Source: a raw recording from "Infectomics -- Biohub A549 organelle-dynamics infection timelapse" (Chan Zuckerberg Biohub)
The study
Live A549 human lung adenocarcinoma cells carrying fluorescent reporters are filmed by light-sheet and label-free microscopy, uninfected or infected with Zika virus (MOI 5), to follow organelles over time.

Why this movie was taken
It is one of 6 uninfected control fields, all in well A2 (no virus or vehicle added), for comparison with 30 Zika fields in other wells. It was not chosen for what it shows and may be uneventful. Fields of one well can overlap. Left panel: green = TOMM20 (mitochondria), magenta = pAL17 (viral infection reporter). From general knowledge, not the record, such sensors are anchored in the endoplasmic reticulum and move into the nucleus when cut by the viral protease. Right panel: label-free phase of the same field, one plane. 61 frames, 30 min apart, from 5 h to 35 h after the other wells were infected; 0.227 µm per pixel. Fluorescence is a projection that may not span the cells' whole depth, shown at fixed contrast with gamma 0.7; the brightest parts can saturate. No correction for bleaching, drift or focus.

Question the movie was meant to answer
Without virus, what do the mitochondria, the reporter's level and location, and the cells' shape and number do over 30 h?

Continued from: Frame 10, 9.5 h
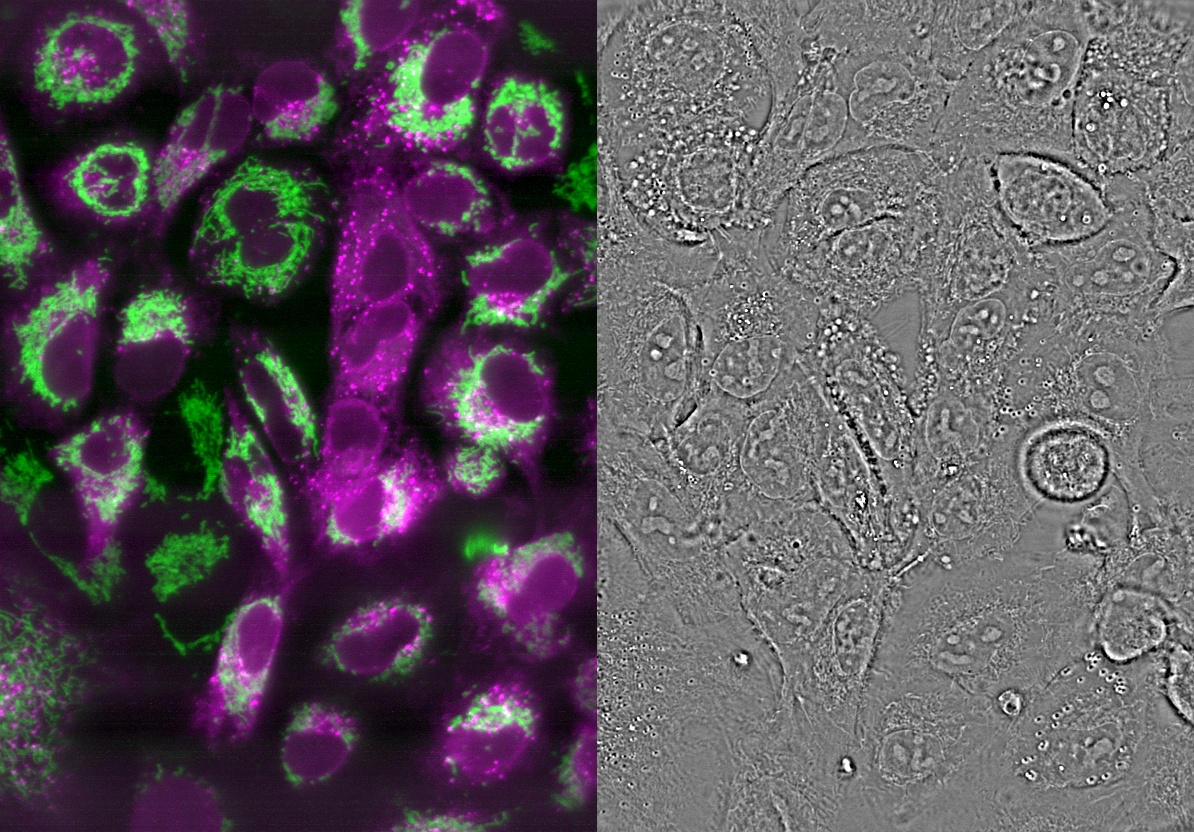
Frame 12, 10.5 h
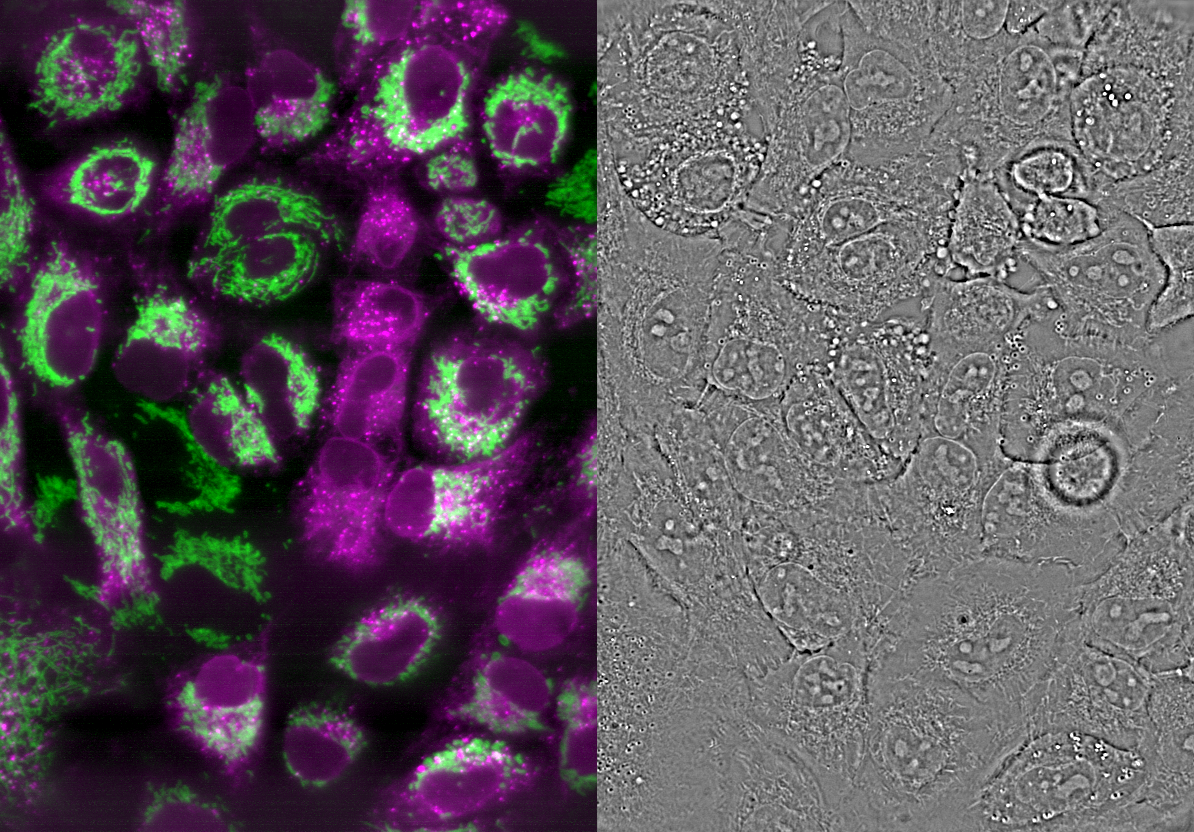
The sheet keeps proliferating, with two more divisions. The undivided upper member of the original pAL17-rich neighbours was interphase at 9.5 h, then became a teardrop on retraction fibres at 10.0 h, with a central plate in phase and a sensor-poor core. By 10.5 h it has two daughters: the lower is flattening around a rimmed nucleus, the upper still compact and angular. To its right, the cell with drawn-in margins rounded and split into two small bodies, each with its own TOMM20-positive cluster.

The long-rounded ball still has no furrow in phase, but its TOMM20 signal disappeared by 10.0 h. Its broader halo suggests that it lifted out of the fluorescence volume; loss of the marker in a dying cell remains possible.

The two spindle-shaped daughters of the three-way division have broadened again, so that shape was transient. At the lower right, the inner daughter of the 9.5 h division had flattened by 10.0 h, with a compact sensor-filled nucleus and its mitochondria gathered to one side. A large, mitochondria-rich territory still holds two nuclei, but a fine phase margin runs between them, so these may be two overlapping cells rather than one binucleate cell.

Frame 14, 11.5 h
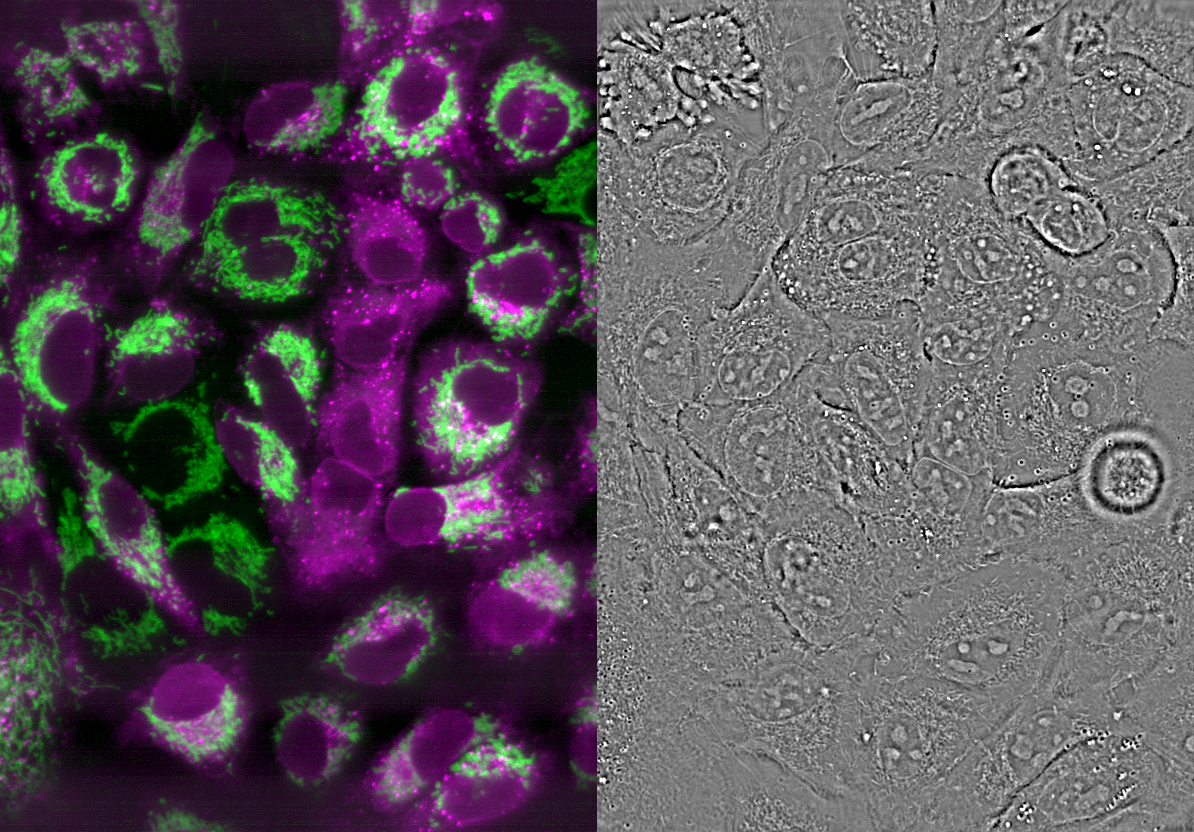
The sheet has gained another division. The vesicle-rich cell at the upper left still had a visible nucleus at 10.5 h, rounded by 11.0 h with mitochondria surrounding pAL17 puncta, and by 11.5 h has become two bodies, each with a TOMM20-positive share. Their margins bulge with blebs, probably where cortical actomyosin pressure pushes membrane outward during mitotic exit; both keep organised mitochondria, which argues against death.

Daughters respread at different rates. The two newest pAL17-rich cells flattened around rimmed nuclei by 11.0 h, so two starting cells now form a chain of four. The pair to their right remains round after an hour, although its lower member has a sensor-filled nucleus.

The mitochondria-dark ball shifted about 9 µm while the cells beneath held position, supporting loose attachment above the sheet; whether it is alive remains unclear. At the lower right, the daughter born at 9.5 h migrated about 22 µm within the hour to press against its vesicle-laden neighbour, so it was motile soon after respreading.

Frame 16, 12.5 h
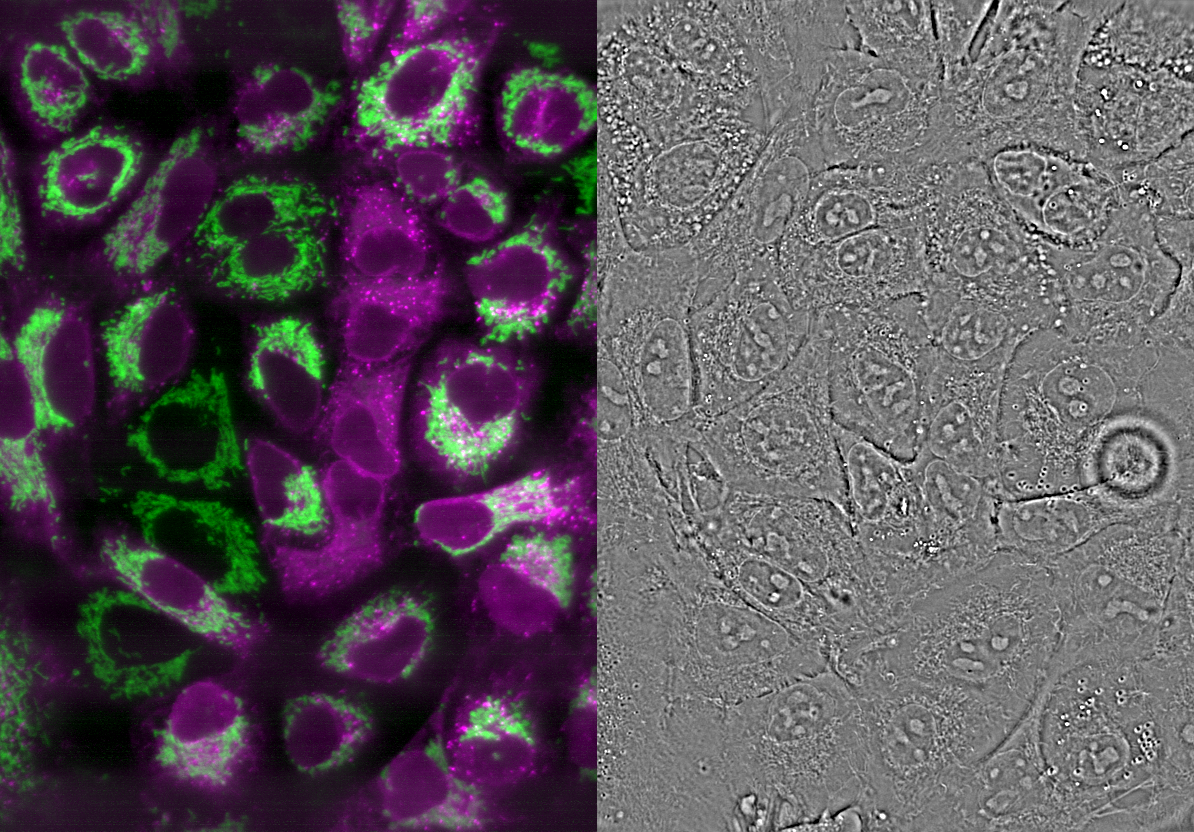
The newest upper-left daughters are returning to interphase quickly. By 12.0 h their blebs had gone, and TOMM20 marked a ring of mitochondria around a separate nucleus in each; both have since stayed spread. The round pair beside the pAL17-rich chain is slower, flattening with distinct nuclei only now, about 2 h after division.

At the lower edge, a cell rounded at 12.0 h and shows blebs at 12.5 h, probably another mitosis, though too little is in view to exclude death.

Interphase cells keep rearranging. One slender cell moved its nucleus about 18 µm between two pAL17-poor neighbours, mitochondria trailing at both ends. At the lower right, the vesicle-laden cell and its smaller neighbour slid past each other while their margins stayed in contact.

In the territory with two nuclei, a curved phase margin still outlines the upper one, as it has at earlier times, which supports two overlapping cells over one binucleate cell. pAL17 distribution is otherwise stable.

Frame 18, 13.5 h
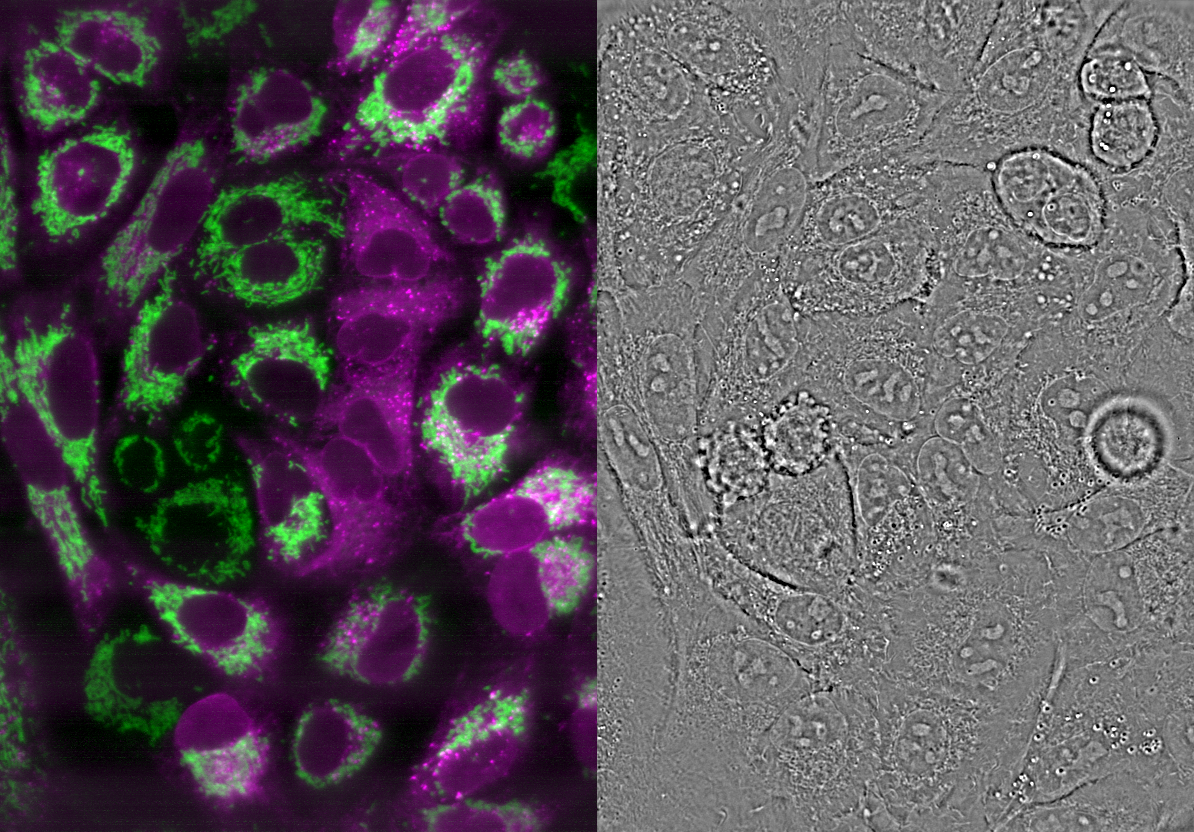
Mitosis continues: two more cells have rounded and divided within the hour. At the upper right, the vesicle-rich cell was round at 13.0 h and is now two daughters. A bright pAL17 line crossed its nucleus at 12.5 h, but a similar line, often bordered by mitochondria, has run there since about 5.0 h. It is therefore probably a lasting fold of the nuclear envelope or a seam between nuclear lobes, and not a sign of approaching mitosis. The strand at 8.0 h differed: it appeared abruptly, as the sensor left the nucleus.

At left centre, a pAL17-poor cell rounded as its mitochondria dimmed and scattered, then split into two strongly blebbing daughters, each with a TOMM20 ring. The neighbour below is drawing in its margins and has lost a clear nuclear outline, its mitochondria loosening into threads, so it may be entering mitosis.

The slow pair beside the pAL17-rich chain has shared one smooth oval outline around two nuclei since 12.0 h. This weakens the reading that it was flattening and raises the possibility of failed cytokinesis, though tight apposition or overlap would look similar.

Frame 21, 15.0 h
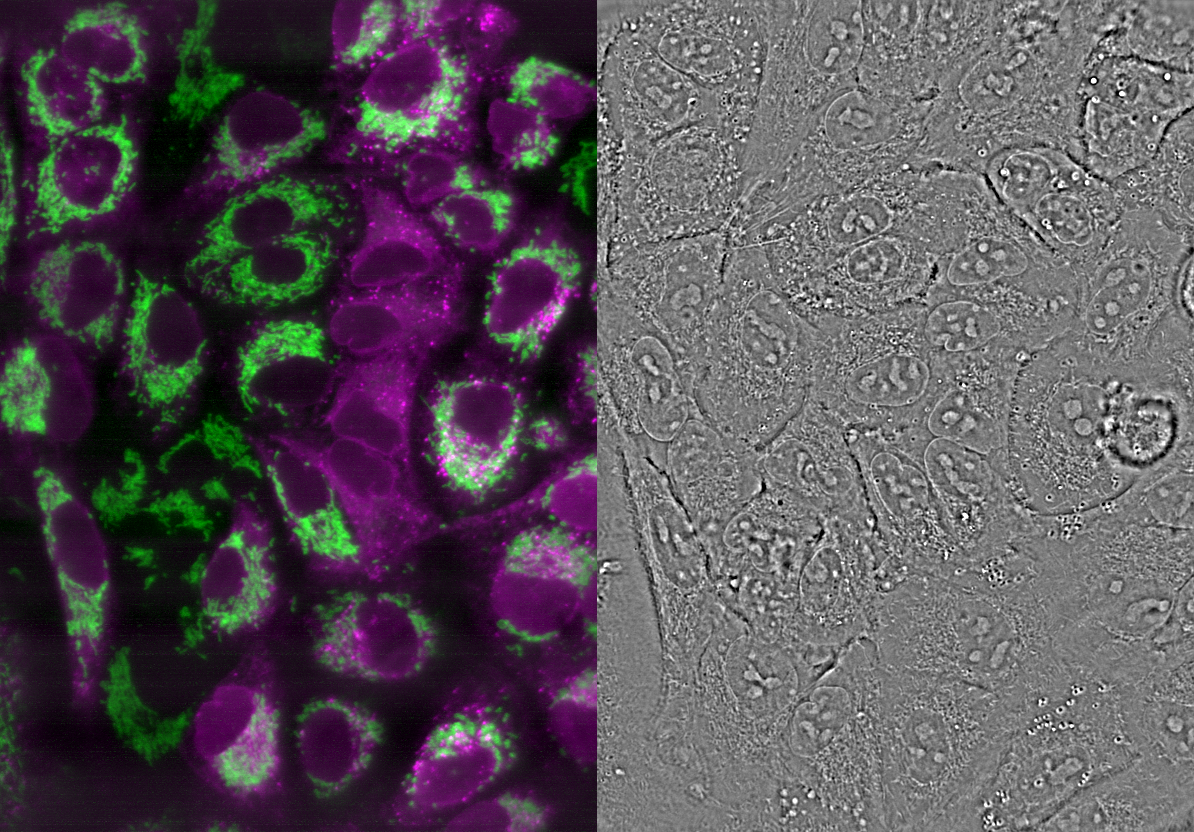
The cell that was drawing in its margins did enter mitosis, and it has left it within the interval. At 14.0 h it was a round, anchored ball with its mitochondria spread into separate threads. By 14.5 h it had given way to a low, rough-surfaced patch with several TOMM20 clusters. By 15.0 h the clusters are fuller, consistent with respreading daughters, though overlap keeps their number unclear. The two blebbing daughters above had already flattened by 14.0 h, their mitochondria moving from a ring to patches. The upper-right pair took longer, spreading by 14.5 h with sensor-filled nuclei.

The long-rounded ball has changed abruptly. At 15.0 h, about 8.5 h after rounding, its smooth outline is blebbed and a little TOMM20 and pAL17 signal has returned there. This favours earlier lifting over complete marker loss. Blebbing could mean death or late mitotic exit.

The slow pair is flattening after all, still holding two adjacent nuclei, so failed cytokinesis remains unresolved. The pAL17-rich chain stays stable, with sensor mainly outside its rimmed nuclei.

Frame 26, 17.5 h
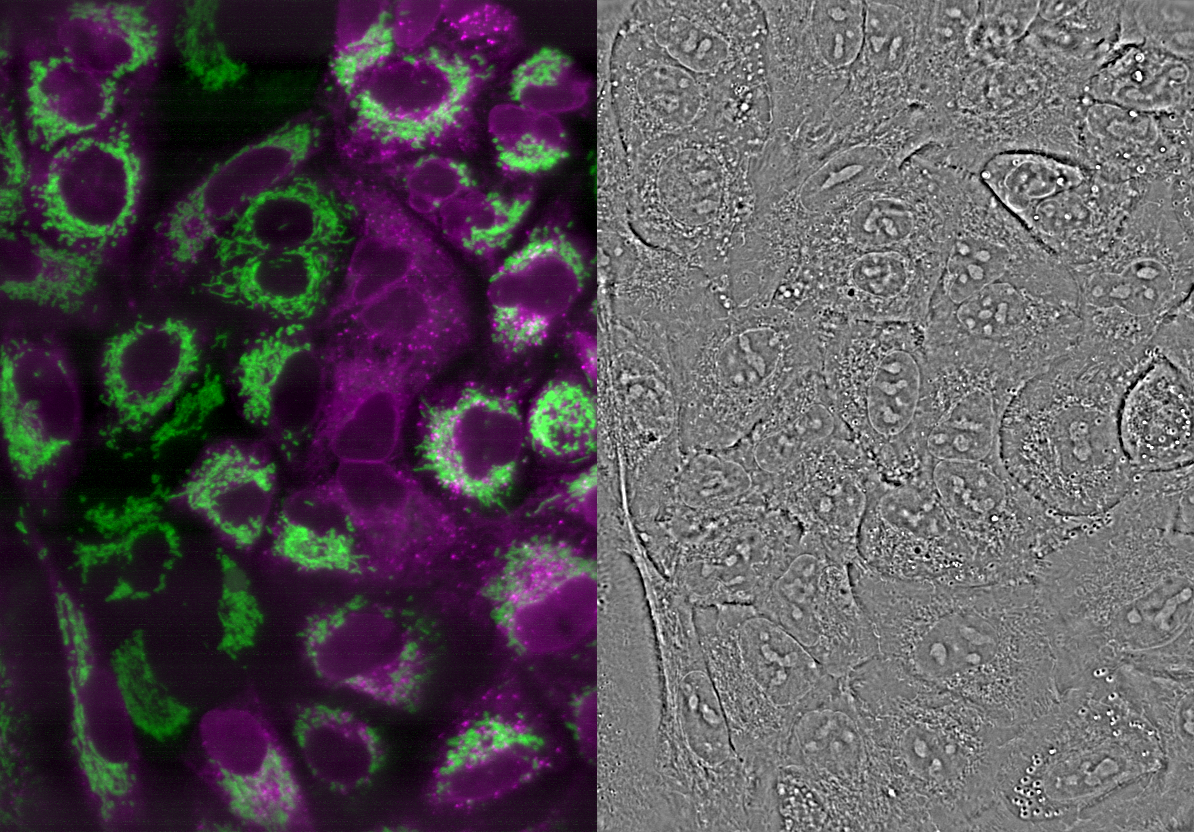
The long-rounded cell may have rejoined the sheet, which would mean it was alive. Its blebs had gone by 15.5 h, it stayed round until 17.0 h, and at 17.5 h the same place holds an angular, sharp-edged cell packed with TOMM20-positive mitochondria. Recovery and renewed adhesion are plausible, but a neighbour pressed against the field edge was also shifting, and a margin there had drawn back on fibres at 17.0 h, so an arriving neighbour could look the same and death remains possible.

No clear division completes inside the field, so cells are mainly migrating and respreading. The slender cell at far left moved its nucleus about 37 µm along its own long axis, with long mitochondrial threads trailing behind, probably aligned on microtubules. Where the pAL17-poor cell divided, mitochondria now border a nucleus, confirming respreading.

The pAL17-rich cells pack together, with bright lines between adjoining nuclei probably marking apposed nuclear envelopes or overlapping membranes. Their dimming is part of a general one: across the whole field pAL17 has fallen by about 45% since 5.0 h and puncta by about half, without matching nuclear accumulation. Bleaching or falling reporter supply therefore fits better than a change private to this lineage, though spreading and turnover could add to it.

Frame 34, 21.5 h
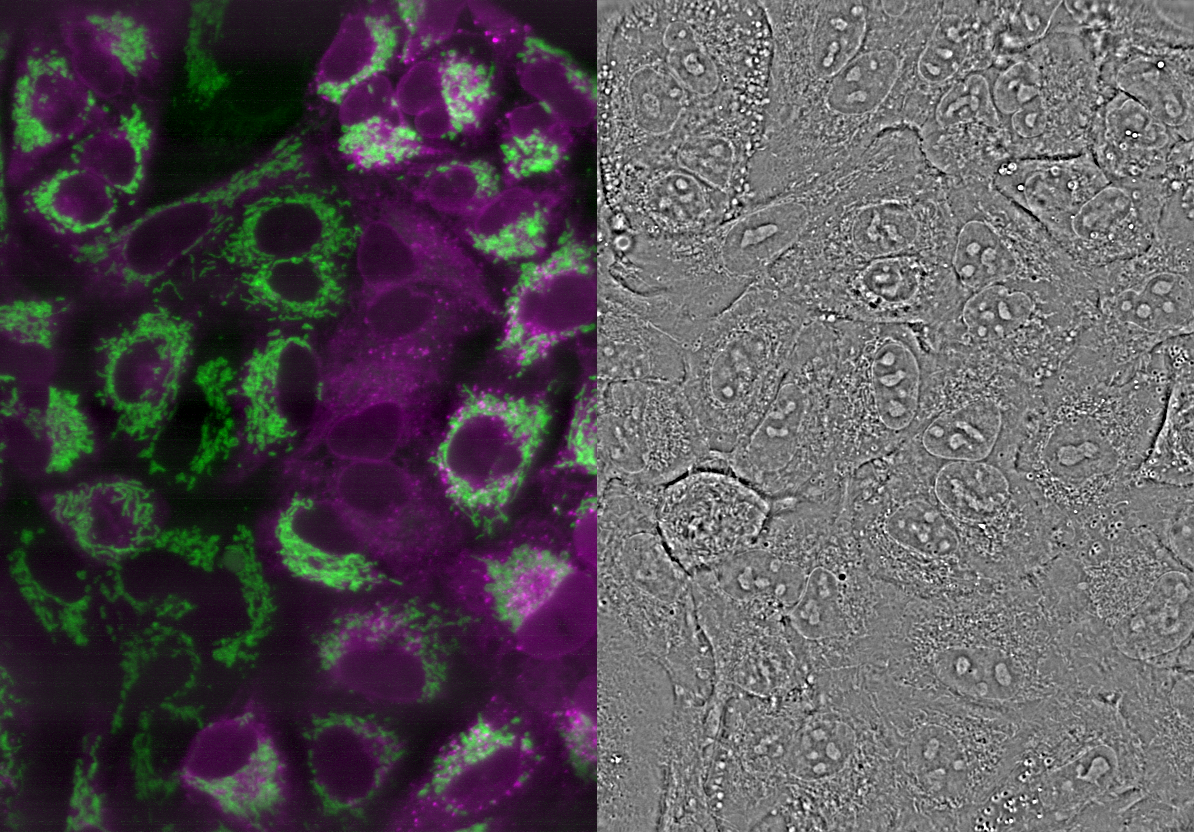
The sheet has returned to active proliferation after the quieter stretch. At the top, the large cell rimmed by mitochondria lost its clear nucleus by 18.0 h, and by 18.5 h it had been replaced by two TOMM20-positive daughters. The upper-left cell still had an intact mitochondrial ring at 18.0 h, rounded at 18.5 h, became two angular bodies by 19.0 h, and regained two rings around pAL17-filled nuclei by 19.5 h. At the left edge, a cell rounded over a plate-like centre at 18.0 h and was two by 18.5 h. At lower left, a pAL17-poor cell rounded at 20.5 h, split by 21.0 h and is already flattening. Another cell at lower left has now rounded, its mitochondria loosened into threads, probably entering mitosis.

The possibly recovered round cell shows threadlike mitochondria at 19.0 h as it moves off the right edge, which would support survival, if it is the same cell. The two-nuclei cell stays undivided. The pAL17-rich chain keeps dimming as its nuclei lie more separately, without the nuclear accumulation expected from sensor cleavage; spreading, dilution or bleaching could explain this.

